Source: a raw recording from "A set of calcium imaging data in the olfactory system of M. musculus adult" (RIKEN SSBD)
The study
In vivo two-photon calcium imaging of the adult mouse olfactory system, from sensory neurons to mitral/tufted (M/T) cells, comparing activity during nasal airflow and during odors at several dilutions.

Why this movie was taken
It is one trial of a concentration series that also includes blanks, other dilutions and benzaldehyde-containing mixtures. A living, tracheotomized mouse receives artificial sniffs, one cycle per 0.6 s (inferred). GCaMP3 (brighter when calcium rises) reports M/T cells, inferred to be their dendrites in glomeruli. The odor is a mixture containing valeraldehyde, 1:100 (inferred from the file label; proportions unknown). Both panels show the same 509 x 24 µm strip, 0.66 µm per displayed pixel. Top: gray fluorescence, lightly smoothed. Bottom: dF/F against the mean of 48-53 s, 4 µm blur: black no change, red +30%, yellow +80%, white +150% or more, blue -25%, cyan -50%. The 207 frames are 0.106 s apart, each the mean of 3 scans, covering 48.0-69.8 s of a 73 s recording. Stimulus times are not recorded; onset near 55 s is inferred from sampled trials of the series. No motion or bleaching correction; detector offset not subtracted; no breathing trace.

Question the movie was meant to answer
Does M/T-cell calcium change around odor delivery at this dilution, and if so where along the strip, in which direction and with what timing relative to the sniff cycle?

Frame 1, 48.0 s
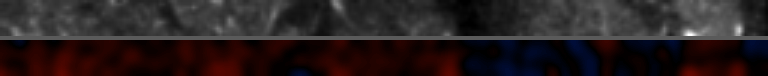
The olfactory bulb's mitral and tufted (M/T) cells are being watched here, probably where their dendritic tufts fill glomeruli. In each glomerulus, axons of sensory neurons sharing one odorant receptor release glutamate onto these tufts, and depolarization lets in calcium, which brightens GCaMP3. Periglomerular and short-axon cells shape that drive with inhibition within and between glomeruli, so an odor can excite some tufts and suppress others. Airflow alone can also drive M/T cells, because many sensory neurons respond to mechanical stimulation as well as odor. Artificial sniffs fix that rhythm at about 0.6 s, so the trial tests what a valeraldehyde-containing mixture adds to, or removes from, the airflow-driven activity.

The M/T cells are now in their pre-odor state, if onset is indeed near 55 s. Resting GCaMP3 shows mottled neuropil crossed by brighter fine processes, separated by dim gaps that may be vessels or spaces between glomeruli. Calcium is slightly above its baseline mean along much of the strip and slightly below it beyond the broad dim gap, all well under 30%. Such small, regional differences could reflect sniff phase, ongoing activity, tissue movement or noise; one frame cannot separate them.

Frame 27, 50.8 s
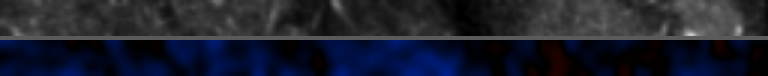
M/T cells on the near side of the broad dim gap are following the artificial sniffs, without any sustained change so far. Across that neuropil, GCaMP3 swings by about 4-7% either side of baseline once every 0.6 s, with lows near 48.4, 49.0, 49.6, 50.2 and 50.8 s. Each airflow pulse probably excites sensory axons, which respond to nasal air pressure in other work (PMC8007577), and calcium falls as M/T cells are inhibited and clear it between pulses.

Beyond the gap, the tufts keep the same rhythm but more weakly, by about 2-3%, and peak nearly 0.1 s later, so they are still slightly raised at 49.0 s when the near side is already low. That argues against uniform brightness flicker, and suggests weaker airflow drive that arrives or builds later. Sniff-linked tissue movement through the focal plane is little supported, because fine processes neither shift nor lose sharpness between highs and lows. The earlier regional difference is therefore better read as a momentary state.

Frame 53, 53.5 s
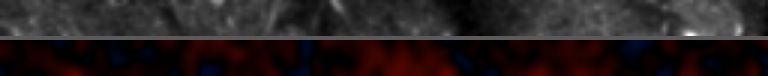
M/T cells still rise and fall around their resting calcium without any lasting shift, as expected if odor has not yet arrived. On the near side of the gap, GCaMP3 peaks near 51.1, 51.7, 52.3, 52.9 and 53.5 s, one 0.6 s cycle apart, and each swing is about as large as in the first three seconds. Average calcium stays within about 1% of baseline in every region. The airflow drive is therefore steady: sensory axons probably give a similar burst at each sniff, and M/T cells recover fully between them.

Beyond the gap, tufts again trail slightly, and are still 3-6% raised at 53.0-53.1 s while the near side is already falling. Their sensory input may arrive a little later, or local inhibition may end it differently. The fine texture keeps its position and relative sharpness through the cycle, which favours calcium over focus movement. This small, regular rhythm is the background an odor response must exceed.

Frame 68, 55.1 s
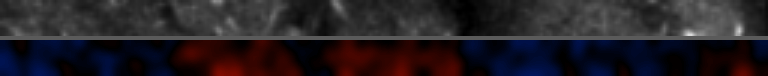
M/T cells keep following the sniffs, but at 55.1 s the near side divides into territories, a probable first sign of odor drive. Across the near side, GCaMP3 reaches lows at 53.8, 54.4 and 55.0 s, one sniff cycle apart, with highs between them no larger than before.

At 55.1 s, two near-side territories bounded by dim gaps are each about 6% above baseline, and 10-13% in places. That is small, yet about 10% above their usual level at this point of the cycle, far more than the rhythm has varied from cycle to cycle. The outer end, slightly below baseline, is at its usual level. Borders at the gaps suggest separate glomeruli with different receptor input, so treating the near side as one unit was too coarse.

Tufts beyond the broad gap rise to about 7% at 54.1-54.3 s, unusually high but brief and probably spontaneous. They are low now, as usual in this phase, so this dip need not be odor-evoked inhibition. An odor response should persist over further cycles.

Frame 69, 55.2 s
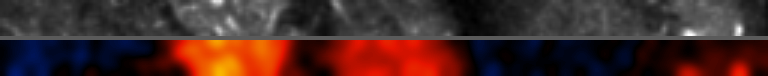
M/T cells in the two near-side territories are now strongly excited, most likely by the odor's first effective sniff. Within about 0.1 s, GCaMP3 in the territory nearer the outer end climbs from about 6% to nearly 50% above baseline, and its neighbour reaches about 27%. Both exceed every earlier sniff-linked swing. In the blank trial the first territory keeps its small rhythm at this time, so its rise needs odor; the neighbour also rises in the blank, but later and more weakly at first.

So fast a rise across whole territories suggests many tufts depolarizing together, as expected if sensory axons sharing a receptor release glutamate in a synchronized burst. The unequal amplitudes probably reflect different receptor sensitivity or local inhibition. The far end beyond the broad gap rises weakly, to about 8% overall and 20% in spots. The near-side outer end stays about 3% below baseline when its sniff high is due, whereas tufts just past the gap are at their usual level. Fine processes brighten in place, which argues against focus movement. Persistence remains untested.

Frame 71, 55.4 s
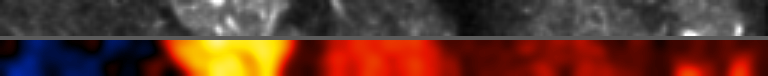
M/T tufts in the more strongly excited near-side territory keep gaining calcium, but the climb is slowing. GCaMP3 there goes from nearly 50% above baseline to about 72% by 55.3 s and 80% by 55.4 s, while its neighbour levels off near 35%. The slowing could mean that receptor input is fading or inhibition is catching up, with GCaMP3 lag prolonging the rise.

The outer-end tufts skip a sniff: they stay about 4% below baseline at 55.2-55.4 s, where every earlier cycle brought them above it. In the blank trial the same tufts rise by about 15% now, apparently driven by the delivery itself. Odor has therefore probably held them down, by inhibition from the excited glomeruli or by reducing their airflow drive.

Beyond the broad gap, tufts begin to respond as well, at about 8% by 55.3 s and 15% by 55.4 s, against their usual 2% in this phase. Airflow rhythm alone does not explain this; it is probably a weak first-sniff odor response, slightly delayed.

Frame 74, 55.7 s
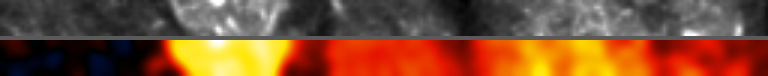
M/T tufts just beyond the broad gap are now strongly recruited by the second effective sniff, one cycle after the near-side territories. Their GCaMP3 holds near 14% above baseline through 55.5 s, doubles to about 27% at 55.6 s, then reaches about 60% by 55.7 s. In this sniff phase they are usually slightly below baseline, so this favours odor drive. Their receptors may be less sensitive and need the odor to build up over a second sniff: in sister trials these tufts respond strongly to a concentrated mixture and weakly or not at all to the most dilute ones. Slow sensory transduction or early inhibition could also delay them.

The strongest near-side territory steps up again, to about 95% at 55.6 s and 100% now, probably as a second burst of receptor input adds to calcium not yet cleared. Its neighbour peaks again near 37%. Both have now stayed high for about a full cycle, the persistence a single variable sniff would not give. Outer-end tufts return only to baseline, while in the blank they are already excited, so odor still seems to hold them back.

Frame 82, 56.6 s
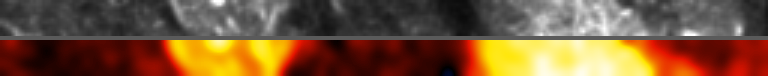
M/T tufts just beyond the broad gap now overtake the near side, while its two territories weaken, so the odor's activity pattern is reshaping over successive sniffs. Beyond the gap, GCaMP3 climbs to about 98% above baseline at 56.0 s, dips to 85% at 56.2 s and rises to about 120% by 56.5 s. Each sniff therefore probably adds receptor input before the calcium from the last one has cleared.

The first-excited territory peaks near 102% at 55.8 s, reaches only 88% on the next sniff and is at about 72% now, perhaps through receptor adaptation or feedback inhibition. Its neighbour has a last clear high of about 33% at 56.2 s, then falls to about 9%. This drop follows a sniff high and is no faster than the fall in the first territory, so it is probably the usual decline between sniffs on top of fading drive; inhibition arriving as the tufts beyond the gap surge could add to it.

Outer-end tufts resume their sniff rhythm and rise to about 9%, still well below the 25% or more they reach in the blank trial.

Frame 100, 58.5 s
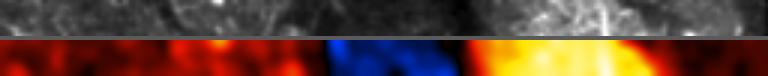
M/T tufts now diverge: those just beyond the broad gap stay excited, the first-excited territory declines and its neighbour is increasingly suppressed. The neighbour's GCaMP3 reaches baseline at 57.1 s, stays below it from 57.5 s and is about 11% low by 58.5 s, with its sniff swing halved. In the blank trial it is excited now, so odor has removed that drive. Inhibition could do this, but in other mice suppressed M/T calcium almost always came with reduced glutamate input (PMC8059884), so lost sensory drive is at least as likely.

The first territory steps down with each sniff, from a high of about 69% at 57.0 s to 47% at 58.2 s, with lows falling to 21%. Such adaptation is typical of high concentrations (PMC8059884).

Odor has also shifted timing: highs in the first territory and beyond the gap come about 0.1 s earlier in the sniff cycle than before odor, a shift absent from the blank. Outer-end tufts are not advanced, so they now trail the first territory by nearly 0.2 s while rising to about 19%. Beyond the gap, calcium swings between about 85 and 120% with each sniff.

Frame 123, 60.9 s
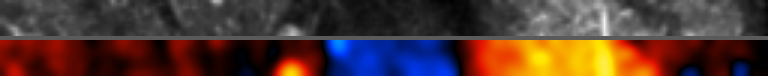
M/T tufts beyond the broad gap, the last strong responders, are losing calcium sniff by sniff, so the excitatory response is waning while the neighbour's suppression deepens. Beyond the gap, GCaMP3 highs shrink from about 117% above baseline at 58.3 s to 107, 100, 93 and 84% by 60.7 s, and the lows fall from about 83 to 62%. Each sniff still adds a clear burst, so odor input continues but is losing strength, through receptor adaptation or inhibition.

The first territory does the same from a lower level: its highs fall from about 40% at 58.8 s to 22% at 60.5 s, and its lows reach 4%. Outer-end tufts keep a steady rhythm with highs of 17-19%, trailing the first territory by nearly 0.2 s.

The neighbour sinks from about 11 to 17% below baseline with only faint sniff modulation, consistent with sustained inhibition or lost drive. At its border with the first territory, a rounded body, possibly a tufted-cell soma, climbs from about 36% to 68%. It brightens in other odor trials too and scarcely in the blank, which favours slow odor-linked calcium over drift into focus.

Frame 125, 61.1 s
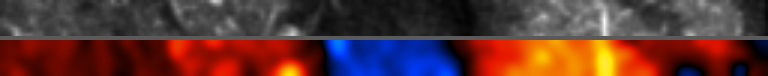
M/T tufts in the first-excited territory still answer a sniff, while those beyond the broad gap almost fail to. Within about 0.2 s, GCaMP3 in the first territory climbs from about 4% to 21% above baseline, as high as one cycle earlier. Its decline has therefore levelled off for now. Sensory axons probably still deliver a synchronized burst there, with little odor contribution needed for a swing this small.

Beyond the gap, tufts slip from about 62% to 51% and then only hold near 52%, where the previous sniff lifted them by more than 20%; the bright process falls least. So nearly absent a burst suggests that their odor input is ending, and what remains is mostly calcium not yet cleared. In sister trials, odor-evoked bursts also stop soon after this time, so delivery is probably about to end or already ending.

The neighbour stays about 18% below baseline, unmoved by the sniff that excites the adjoining territory, which suggests that its inhibition, or loss of drive, continues.

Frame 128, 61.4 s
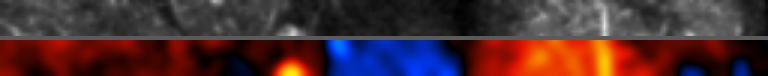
M/T tufts in the first-excited territory complete another sniff cycle, and the outer-end tufts follow with a short lag. In the first territory, GCaMP3 falls from about 21% above baseline at 61.1 s to 4% by 61.4 s. Outer-end tufts instead rise to about 17% at 61.2-61.3 s, then drop. Before odor these two groups peaked almost together; the lag of 0.1-0.2 s arose because odor moved the first territory's bursts earlier in the sniff. In other mice, too, stronger M/T responses come earlier in the sniff (PMC4672005). So even with little excess calcium left at its low, the first territory has not yet returned to its airflow-driven timing.

Beyond the broad gap, tufts decline to about 38% with hardly any burst, consistent with slow clearance after their odor input has ended. The neighbour remains about 17-19% below baseline through the cycle. The rounded body stays near 75%, so whatever raises its signal is not following this sniff.

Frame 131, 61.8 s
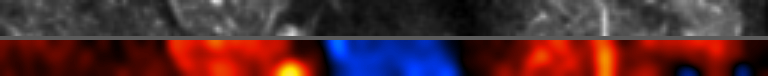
M/T tufts in the first-excited territory fire another sniff-paced burst, and their answer to each sniff is now growing rather than shrinking. GCaMP3 there is at about 2% just after 61.4 s, then climbs within about 0.2 s to 28% above baseline, more than the 21% of the previous sniff. Odor delivery has probably just ended: in both most dilute sister trials the evoked excitation collapses at this time. There the first territory falls to baseline, whereas after a concentrated benzaldehyde mixture it rises, as here. Growth after a concentrated odor suggests release from adaptation or inhibition while some odor still lingers. A single larger burst does not yet establish recovery.

Outer-end tufts are near their low at 61.7 s while the first territory rises, keeping the phase offset. The far end also starts to climb, to about 15%.

Just beyond the broad gap, tufts keep declining to about 24%, with the bright process near 50%, consistent with clearance. The neighbour stays about 18% below baseline, and the rounded body stays near 80%, both without clear sniff modulation.

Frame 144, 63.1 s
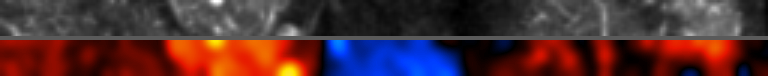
M/T tufts in the first-excited territory now rebound: each sniff evokes a larger calcium rise, while excitation beyond the broad gap keeps fading. GCaMP3 in the first territory peaks at about 45% above baseline at 62.4 s and 56% at 62.9 s. Its lows also rise, to about 15% at 62.1 s and 24% at 62.7 s, so calcium is building up across cycles. These highs exceed the pre-odor swings, so simple recovery of airflow drive does not suffice. With delivery probably over, receptors that had adapted may respond again as lingering odor thins into a more effective range, or inhibition may lift. The bursts keep their odor-advanced timing, which favours remaining odor drive. Relative sharpness does not change between highs and lows, so focus movement is unlikely to make them.

Just beyond the gap, tufts fall to about 10%, and the bright process to 20%, consistent with continuing clearance. The far end rises to about 25% overall, twice that in its brightest part, before easing slightly, with little sniff modulation. The neighbour sits about 20% below baseline, so any release is not shared by it.

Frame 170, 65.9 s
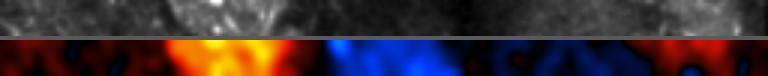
M/T tufts in the first-excited territory now hold a sniff-paced plateau, while those just beyond the broad gap finish their odor response. In the first territory, GCaMP3 highs level off at about 60% above baseline from 63.6 s on, while lows rise from about 30 to 38%. Input per sniff probably now balances clearance, whether from release of inhibition or lingering odor.

Just beyond the gap, tufts and their bright process reach baseline by about 64.5 s, then about 5% below it. The blank trial drifts down by as much, so that level is not specific to odor. What is specific is that their sniff rhythm has almost vanished, although it persists in the blank: airflow no longer drives these tufts visibly. The far end declines from about 21 to 12%, making the sustained rebound largely specific to the first territory.

The rounded body falls from about 78% to 17% while that territory stays high, so the two signals are independent. The neighbour remains about 20% below baseline and without sniff rhythm, so its suppression outlasts the excitation beyond the gap and does not need it to continue.

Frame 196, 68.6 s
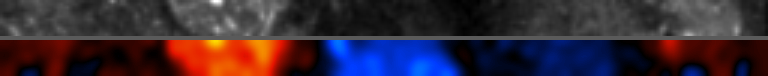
M/T tufts in the first-excited territory stay active, but each sniff now modulates them less. GCaMP3 there still averages about 50% above baseline, yet its swing narrows from roughly 13% either side to less than 10%: highs slip from about 62% at 65.9 s to 56% at 67.7 s, while most lows lie above those of the previous interval. The drive has therefore not eased overall but become less pulsed. Sensory input may be turning more continuous, a pattern seen for glutamate in other glomeruli (PMC8059884), or calcium may be clearing more slowly.

Outer-end tufts rise to about 14% at 67.3 s and are near baseline at 66.3 and 68.2 s. Their highs trail the first territory's by about 0.1 s, as during odor, a stable phase offset.

The neighbour remains about 20% below baseline in every phase, consistent with lasting inhibition or lost drive. Just beyond the gap, calcium sits 6-7% below baseline with no visible sniff rhythm. A similar mean offset occurs in the blank, but the lost rhythm does not. The far end stays weakly raised, near 8-10%.

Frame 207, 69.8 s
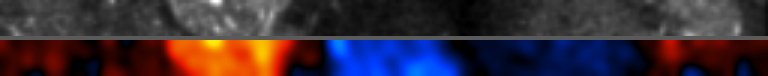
M/T cells end the movie in a divided steady state: the first-excited territory remains active while its neighbour stays suppressed. The first territory's GCaMP3 stays between about 40 and 55% above baseline, averaging 50%, and its swing with each sniff has shrunk to about 5% either side, the size it had before odor. Airflow-sized pulses now ride on a raised, nearly constant level, so input and clearance look balanced.

Outer-end tufts peak at about 10% near 69.0 and 69.6 s and are at baseline at 68.7 and 69.4 s, as the first territory rises. This repeats the lag of 0.1-0.2 s and argues against shared brightness flicker.

The neighbour stays about 21% below baseline and tufts beyond the gap about 6% below, both almost without sniff rhythm. Neither recovers, nearly 15 s after inferred onset. In the blank trial, both keep a rhythm of about 4% and the neighbour ends only about 8% low, so slow drift alone does not explain the suppression here; the tissue has shifted sideways by only about 1 µm. Lasting inhibition or lost sensory drive remain the candidates.

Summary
Sensory axons bring airflow and odor signals to glomeruli, where they excite M/T-cell tufts while local interneurons inhibit them; GCaMP3 reports the resulting calcium. From 48 to 55 s, tufts swung by about 2-7% with each 0.6 s sniff. At 55.1-55.2 s, two near-side territories, probably separate glomeruli, were excited together: the first reached nearly 50% and peaked near 100%, its neighbour about 37%. Outer-end tufts skipped one sniff response. Tufts beyond the broad gap responded weakly at 55.3-55.4 s, strongly from 55.7 s, and reached about 120% by 56.5 s, pulsing with each sniff. Bursts there and in the first territory also moved about 0.1 s earlier in the sniff. The neighbour fell below baseline for good from 57.5 s and sank to about 20% low by 62 s, losing its sniff rhythm. The first territory adapted in a sniff-paced staircase to near baseline by 61.5 s. Beyond the gap, bursts shrank from 58.3 s, almost stopped by 61.2 s, and calcium was back to baseline by about 64.5 s. The first territory rebounded to about 60% at 63.6-66 s and still averaged 50% at the end, with smaller sniff swings. Different receptor input, adaptation and inhibition probably produced these separate time courses.

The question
Largely answered for this trial. M/T calcium clearly changes around the inferred onset, in different directions along the strip. At 55.2 s both near-side territories are excited; by 58.5 s the tufts beyond the gap dominate, the first territory has weakened and its neighbour is suppressed; at 69.8 s the first territory is high and the neighbour low. The blank trial also shows an event from about 55.3 to 61.5 s: the outer end and the neighbour are excited by roughly 30%. Part of the neighbour's early rise may therefore come from delivery itself. The strong responses of the first territory and beyond the gap, the neighbour's suppression and the held-back outer end are absent from the blank and so are probably odor effects. Delivery probably ends at about 61-62 s, when several sister trials change together. Sniff locking is present from the start; odor advances the first territory by about 0.14 s, leaving outer-end tufts trailing by 0.1-0.2 s, whereas before odor both peaked together. Without stimulus times or a breathing trace, true latency and absolute sniff phase remain unknown. Dependence on dilution rests on one trial each.

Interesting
1. The neighbour switches from excitation to suppression that never recovers here and abolishes its sniff rhythm. At 1:300 of the benzaldehyde mixture it is suppressed only until odor ends; at 1:8100 of either mixture it stays excited while odor lasts. Suppression goes with strong excitation beyond the gap, as lateral inhibition would predict, yet outlasts it. Elsewhere, suppressed M/T calcium mostly mirrored reduced glutamate input (PMC8059884). The sign change is clear, the cause uncertain. Image glutamate and calcium together, then block GABA receptors locally.

2. The first territory rebounds when odor probably ends, here and after 1:300 benzaldehyde mixture, but hardly at 1:8100, where it responds strongly until the end and then falls to baseline. High odor may over-adapt its receptors, which respond again as lingering odor thins; release from inhibition is the alternative. The rebound is secure, its mechanism speculative. Record odor with a photoionization detector and image sensory axons through offset.

3. Odor shifts bursts earlier in the sniff cycle in the responding tufts, while outer-end tufts are not advanced, so relative timing along the strip changes. The blank shows no such shift, which makes brain movement an unlikely cause. Because a slow indicator blurs timing, confirm it with a faster one and a recorded airflow trace across dilutions.

